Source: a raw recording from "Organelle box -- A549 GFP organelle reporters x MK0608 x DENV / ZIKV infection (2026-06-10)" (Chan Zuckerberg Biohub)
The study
Live A549 human lung adenocarcinoma cells carrying a GFP organelle marker and an mCherry virus reporter are imaged with or without dengue or Zika infection, and with MK-0608, an inhibitor of viral genome replication, or its solvent DMSO.

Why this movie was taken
It is one of 16 fields from well C1, dengue virus plus DMSO (vehicle); fields may overlap and are not independent replicates. Other wells with this marker are dengue plus MK-0608 and uninfected with either treatment. Top left: GFP-SEC61B, an endoplasmic reticulum marker (maximum projection, perhaps not the whole cell depth). Top right: label-free phase, one plane. Bottom left: mCherry pAL40, the dengue infection sensor; from general knowledge, not the record, such sensors are anchored in the ER and are released to the nucleus when cut by viral protease. Bottom right: merge, GFP green, mCherry magenta. Spinning-disk confocal, 0.352 µm per pixel. Four frames, 0, 6, 12 and 18 h after the first, which was a few hours after virus addition (exact time and dose not given). Cells can move, divide or detach unseen between frames. Display gamma 0.7, fixed contrast; bright parts can saturate. No bleaching, drift or focus correction.

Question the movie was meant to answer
No specific question is stated; do the sensor's location, the ER marker or the cells' appearance change over 18 h, and if so, when and in which cells?

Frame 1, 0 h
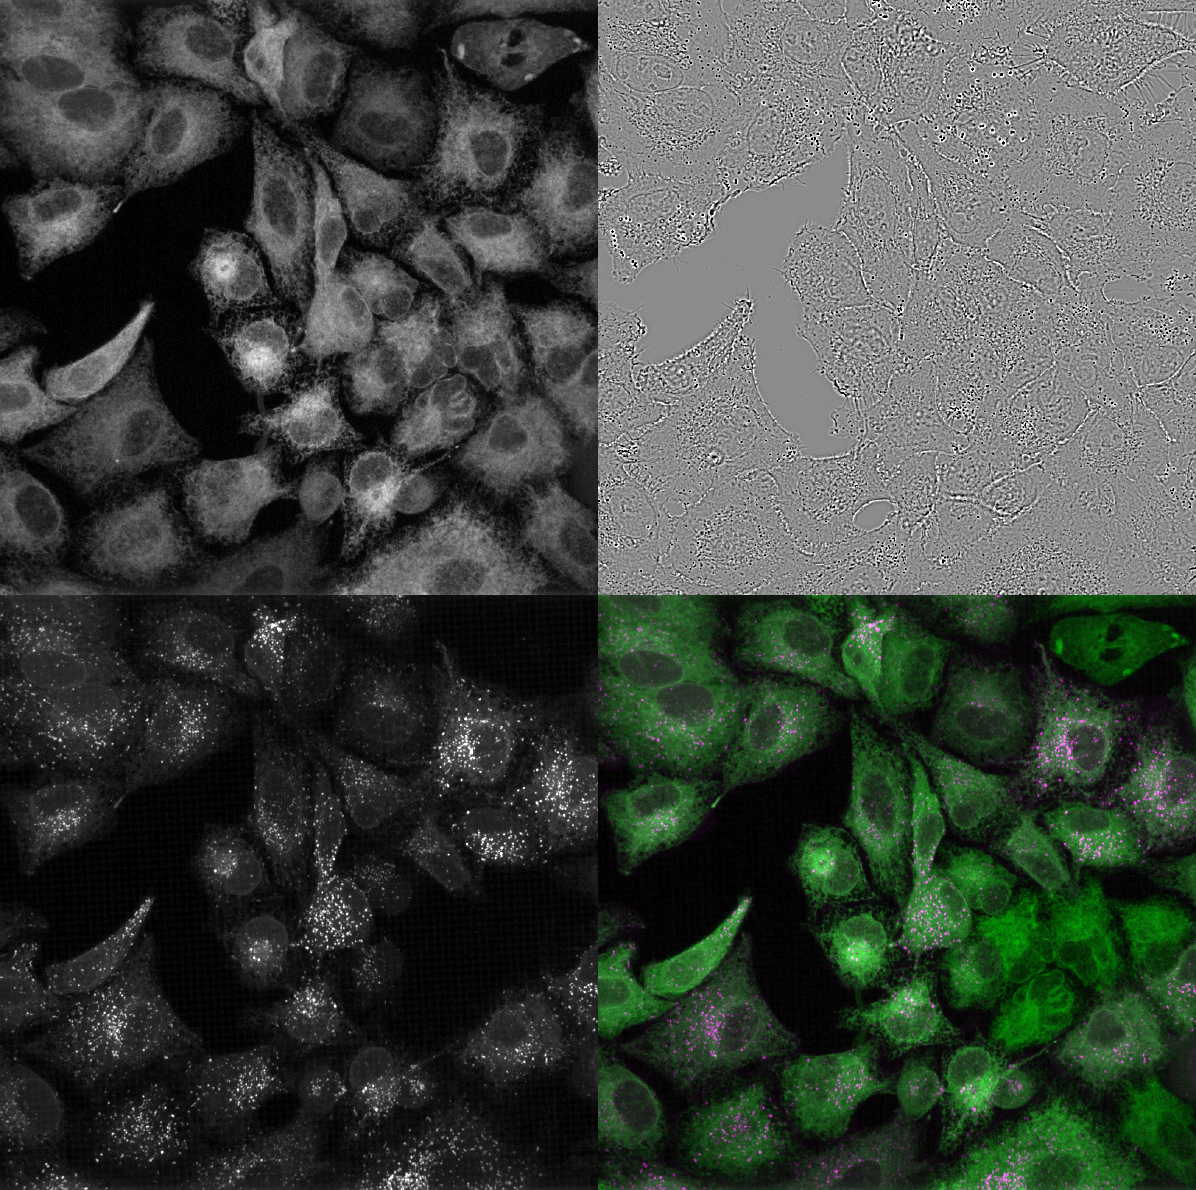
These A549 lung carcinoma cells carry two readouts of dengue infection. GFP-SEC61B, a tail-anchored translocon subunit, marks the ER, the membrane on which dengue translates its polyprotein and builds its replication compartments. The mCherry sensor should be tethered to that same ER. When viral NS2B-NS3 protease cuts it, the freed mCherry should enter the nucleus, so a filled nucleus would report active viral protein production. Because this well received only DMSO, replication is not drug-blocked.

At this first time point the cells do not yet report infection, which does not mean they are uninfected: virus was added some hours earlier, and protease may still be too scarce to detect. In most of them SEC61B forms a continuous nuclear envelope and a network that loosens toward the thin cell margin. A few compact cells beside the open gap concentrate ER next to the nucleus; their thickness probably explains this, because uninfected cells in this experiment do the same.

The sensor gives only dim reticular and nuclear-rim signal plus many bright, often perinuclear puncta, and no nucleus is clearly filled. Uninfected cells carry the same puncta, so these are probably endolysosomes holding degradation-resistant mCherry, or aggregates, rather than replication sites. Sensor level varies widely, and a cluster of SEC61B-bright cells has almost none, so those cells could be infected without reporting it. Phase shows a spread, attached, nearly confluent layer without widespread death. One sensor-poor cell near the upper edge is probably in anaphase, its ER excluded from two separated dark patches, so the population is still cycling.

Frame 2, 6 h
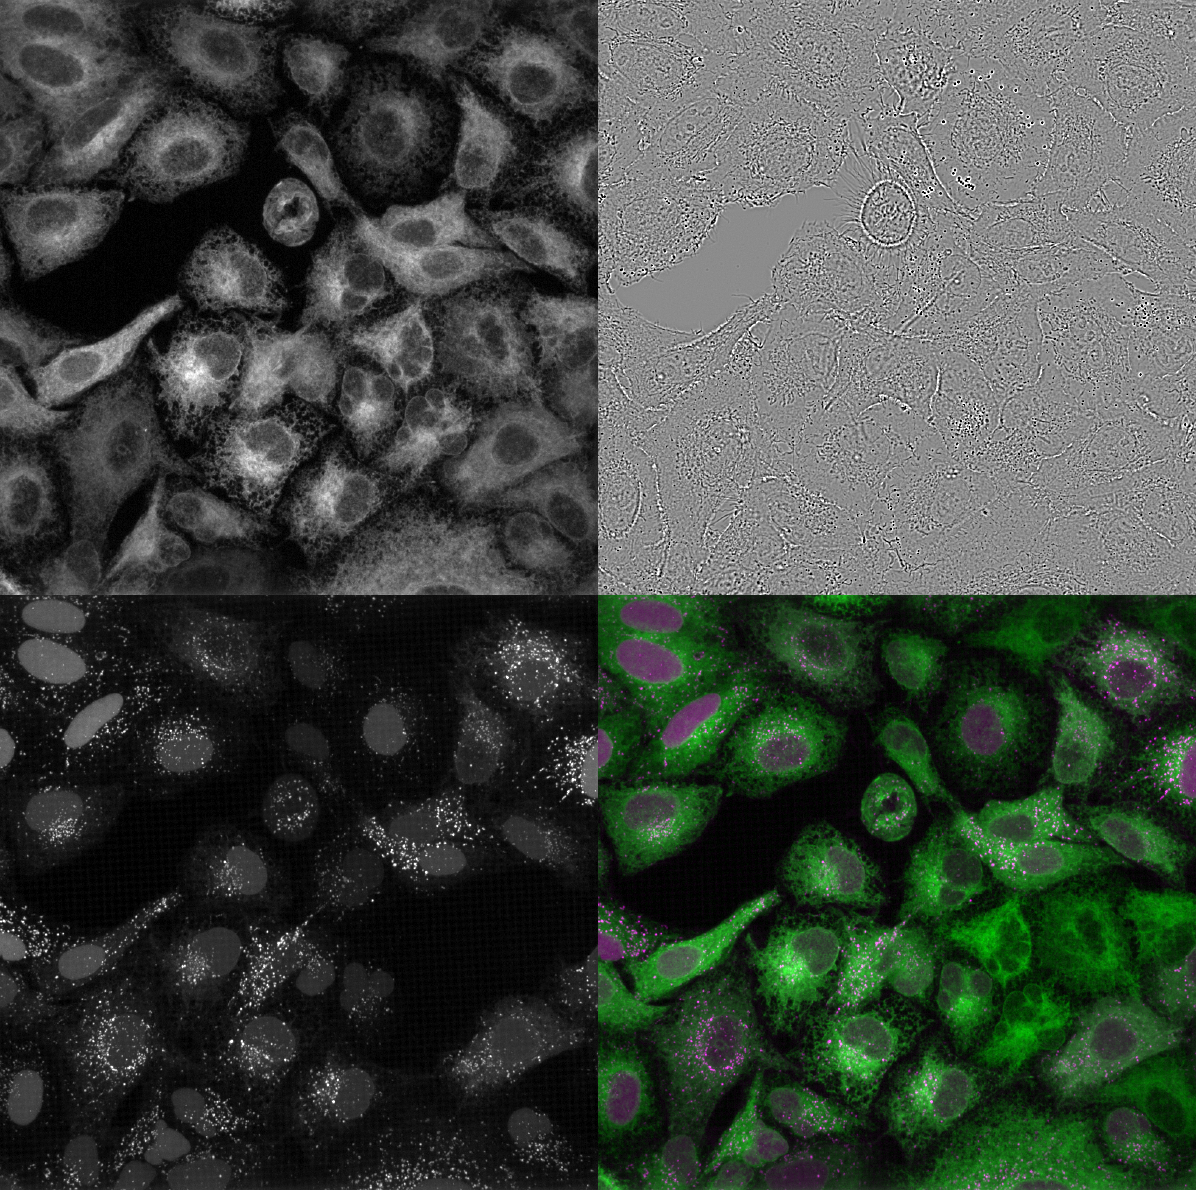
Dengue protease has probably become active in many cells during these six hours. About a dozen nuclei are now evenly filled with mCherry, where none was at 0 h, as expected if NS2B-NS3 has cut it from the ER and nuclear import has gathered the freed fragment. That would mean viral RNA is being translated; it does not measure replication directly. Uninfected fields show almost no filled nuclei at this time, which supports a viral cause. Filling is uneven, strongest in several cells far from the sensor-poor cluster, and reflects both sensor supply and the timing of cleavage. The giant cell at the lower edge joins in: its nucleus, darker than its cytoplasm at 0 h, is now brighter. Puncta persist beside filled nuclei, so this mCherry pool was not all released. The sensor-poor cells, some with lobed or multiple nuclei, still cannot report.

Several central cells hold dense juxtanuclear SEC61B with a coarser outer network. This could be the start of ER remodelling, but the concentrations are broad and no brighter than those in some uninfected cells, and the brightest nuclei often sit in more even ER. Cleavage is therefore the firmer sign of infection at this stage.

One rounded cell on retraction fibres, its ER surrounding a dark centre, is probably in mitosis; mCherry not held in puncta is spread through its body, as expected once the nuclear envelope opens. Neighbours have narrowed the gap, without obvious widespread death.

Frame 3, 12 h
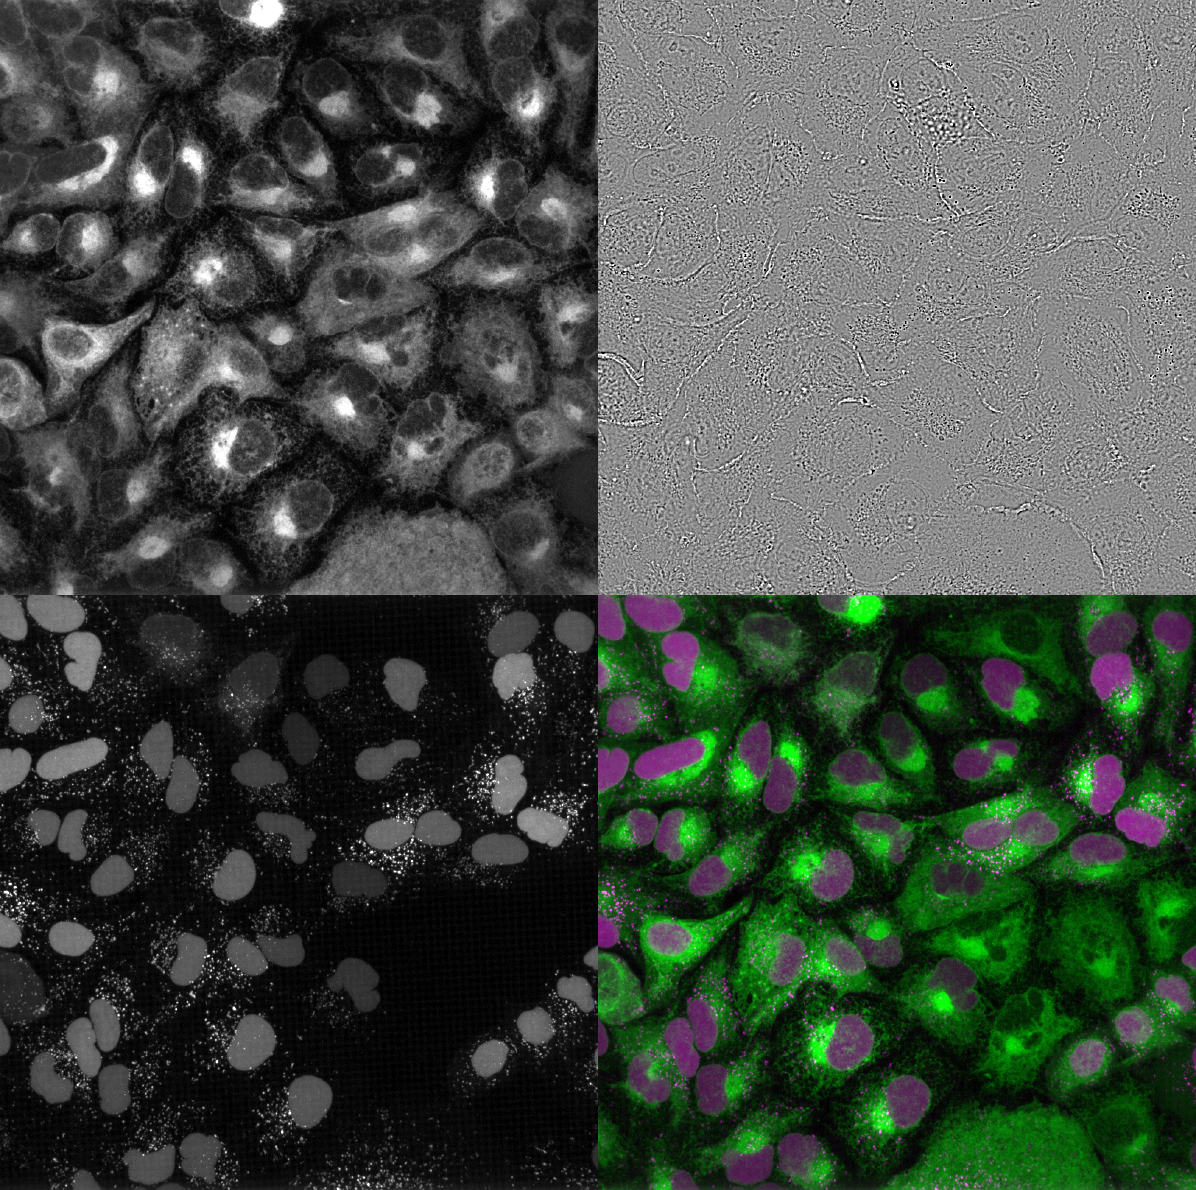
Infection now appears to have reached most cells, and their ER is being reorganised. In cell after cell SEC61B has gathered into a dense mass on one side of the nucleus, leaving a thinner outer network; compact masses rise from fewer than ten to about thirty in this field, each typically around 40 µm². Zika concentrates ER into similar perinuclear masses containing viral proteins and double-stranded RNA, and dengue also replicates in such compartments [PMC10754076]. That makes replication compartments the likely reading, though nothing here labels them and ER stress could contribute. Uninfected fields, and dengue fields given MK-0608, show few such masses at this time, so forming them seems to need the virus and probably genome replication. Many nuclei are kidney-shaped with the mass in the hollow, as if it indents them, although uninfected cells also have lobed nuclei.

mCherry fills most nuclei of sensor-carrying cells, and more brightly than at 6 h, so protease cleavage has probably continued. The masses also appear in cells with little or no sensor, suggesting that some non-reporters are infected. The two readouts are not locked together: one cell has a filled nucleus but still-even ER, while two near the upper edge keep reticular sensor and lack a compact mass, perhaps uninfected or lagging.

Cells have closed the gap. One at the left edge has rounded, with mCherry through its whole body, probably in mitosis, so division continues in infected culture. Phase shows no widespread detachment, so remodelling precedes any overt cell death here.

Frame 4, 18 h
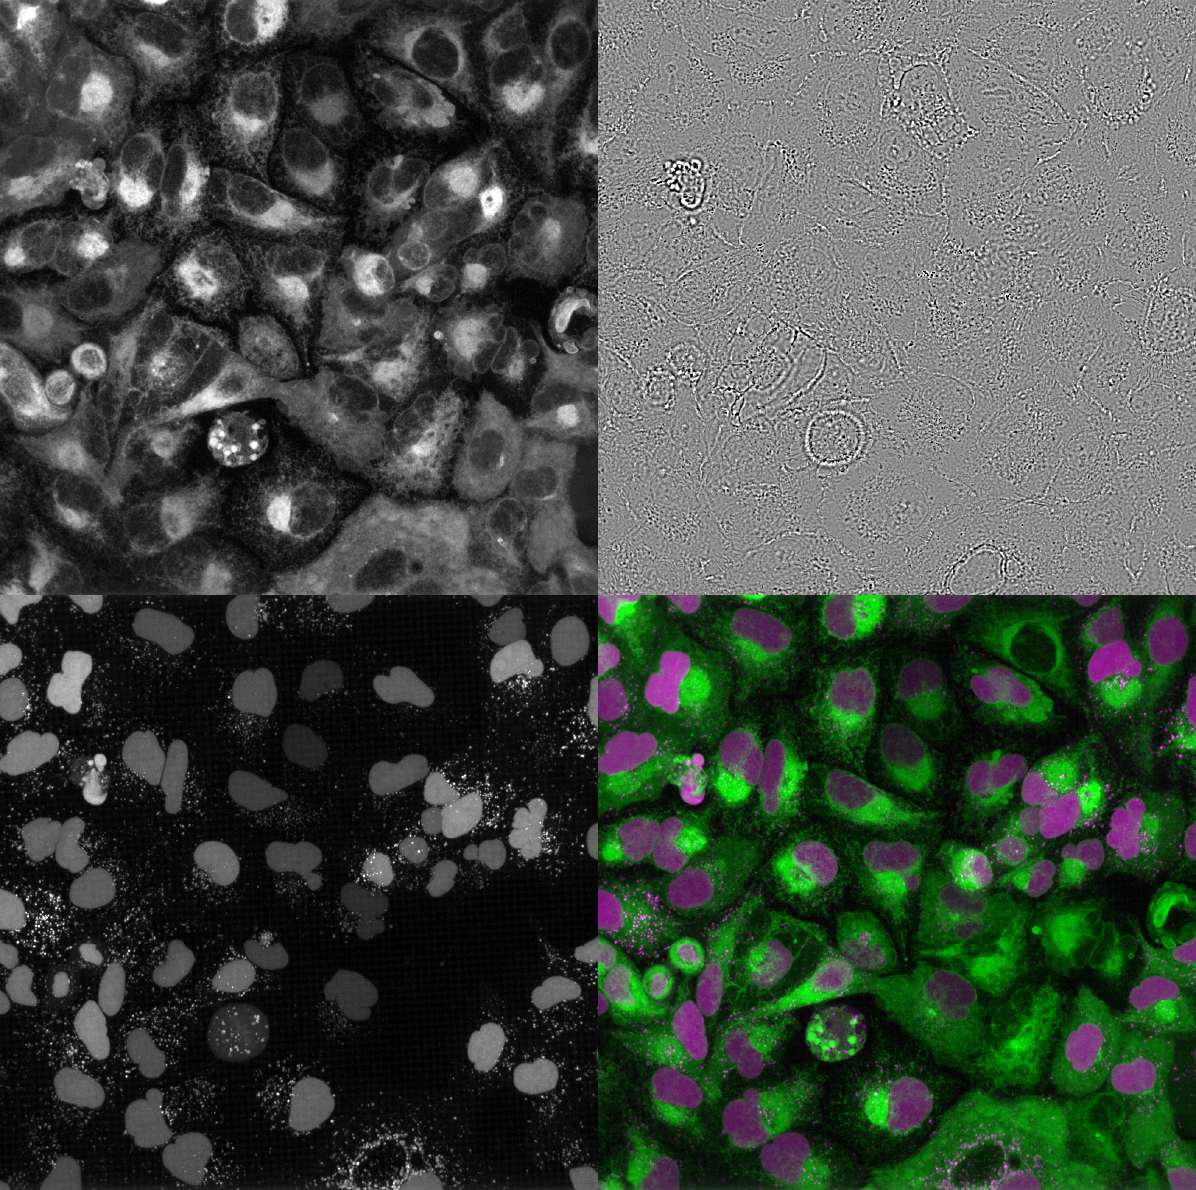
Infection has caught up with laggards, and at least one cell now appears to be dying. The two upper-edge cells that held reticular sensor at 12 h, judged by position, now have mCherry-filled nuclei, and the lower one has gathered a juxtanuclear ER mass. They were therefore probably lagging, not uninfected. The giant cell at the lower edge has a large dark oval that could pass for an empty nucleus, but a filled nucleus lies beside it, cut by the image edge. The oval has a sharp phase outline, a smaller companion and a tight coat of sensor puncta, so it is more likely a vacuole, or perhaps an engulfed unlabelled cell.

Elsewhere, compact ER masses have spread to more cells, and indented or lobed nuclei persist, so remodelling is sustained. One cell on the left has broken into blebs with condensed mCherry fragments, resembling apoptosis. A rounded cell lies where a strongly remodelled one had been, its SEC61B collapsed into globules and mCherry spread through the body. Opening of the nuclear envelope in mitosis would release mCherry in the same way, so this may be a remodelled cell trying to divide or a dying one; its sensor has not all leaked out. Two small round cells with small filled nuclei now sit close to where a rounded cell stood at the left edge, and are probably its daughters. A sensor-poor cell at the right edge, rounded on retraction fibres, may also be dividing. Most cells remain attached, so death, whether caused by virus or by imaging stress, lags behind remodelling.

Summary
Dengue translates and replicates on ER membranes. Here SEC61B displays that ER, while the mCherry sensor should leave it for the nucleus once viral protease cuts it. At 0 h most cells kept a reticular ER and no nucleus was clearly filled. By 6 h about a dozen nuclei had filled, unevenly, which fits early protease activity, while ER beside the nucleus was at most beginning to gather. By 12 h most sensor-carrying cells had filled nuclei, and compact juxtanuclear ER masses were widespread, often lying in a nuclear hollow. By 18 h two probable laggards had filled too, and masses were still more numerous. One cell had fragmented in a way that resembles apoptosis; a rounded cell with globular ER was dying or dividing abnormally; most cells stayed attached and some still divided. The likely order is protein production, then ER remodelling, then limited death, although individual cells do not follow one strict sequence.

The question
Largely answered. Sensor location changes clearly: filled nuclei number about 0, 13, 28 and 35 at the four times, and sensor-poor cells cannot be scored reliably. The ER marker changes mainly between 6 and 12 h, with about 3, 8, 31 and 43 compact masses, including some in sensor-poor cells. A second field of this well follows the same course. Cell appearance changes less: the gap closes by 12 h, as gaps also do without virus, and fragmentation or abnormal rounding affects a few cells at 18 h. In two uninfected DMSO fields almost no nuclei fill and masses stay at seven or fewer, so both main changes are linked to dengue. In two dengue fields with MK-0608, nuclei fill later, about 30 per field by 18 h, but masses stay at eight or fewer. With one well per condition examined, and six-hour intervals, cell identities, exact order and well-to-well variation remain uncertain. A similar dengue protease reporter began to move into the nucleus about 8 h after infection [PMC9640912], compatible with the timing here.

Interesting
1. The ER mass often occupies a nuclear hollow at 12 and 18 h. Growing viral membranes might deform the nucleus, or ER might collect at an existing dent, since lobed nuclei occur earlier and in uninfected cells. The association is clear; causation is uncertain. Tracking every 15–30 minutes with lamin and dsRNA or NS3 labels, against uninfected cells, would test it.

2. Under MK-0608 the sensor still reports by 18 h, yet the compact ER masses hardly appear. Protease made from incoming genomes might be enough to cut the sensor, while the masses need newly copied RNA or much more viral protein; or the drug might only delay both. I favour the first two together, with moderate confidence. Viral RNA counts and NS3 staining in drug-treated cells, followed beyond 18 h, would separate these.

3. Near the right-centre, several small mCherry-filled bodies cluster at 18 h where fewer, larger nuclei lay at 12 h. SEC61B outlines several of them, as a nuclear envelope would, which favours micronuclei after faulty division or small daughter cells over apoptotic fragments. My confidence is moderate. A DNA marker, membrane label and caspase reporter at short intervals would distinguish them.

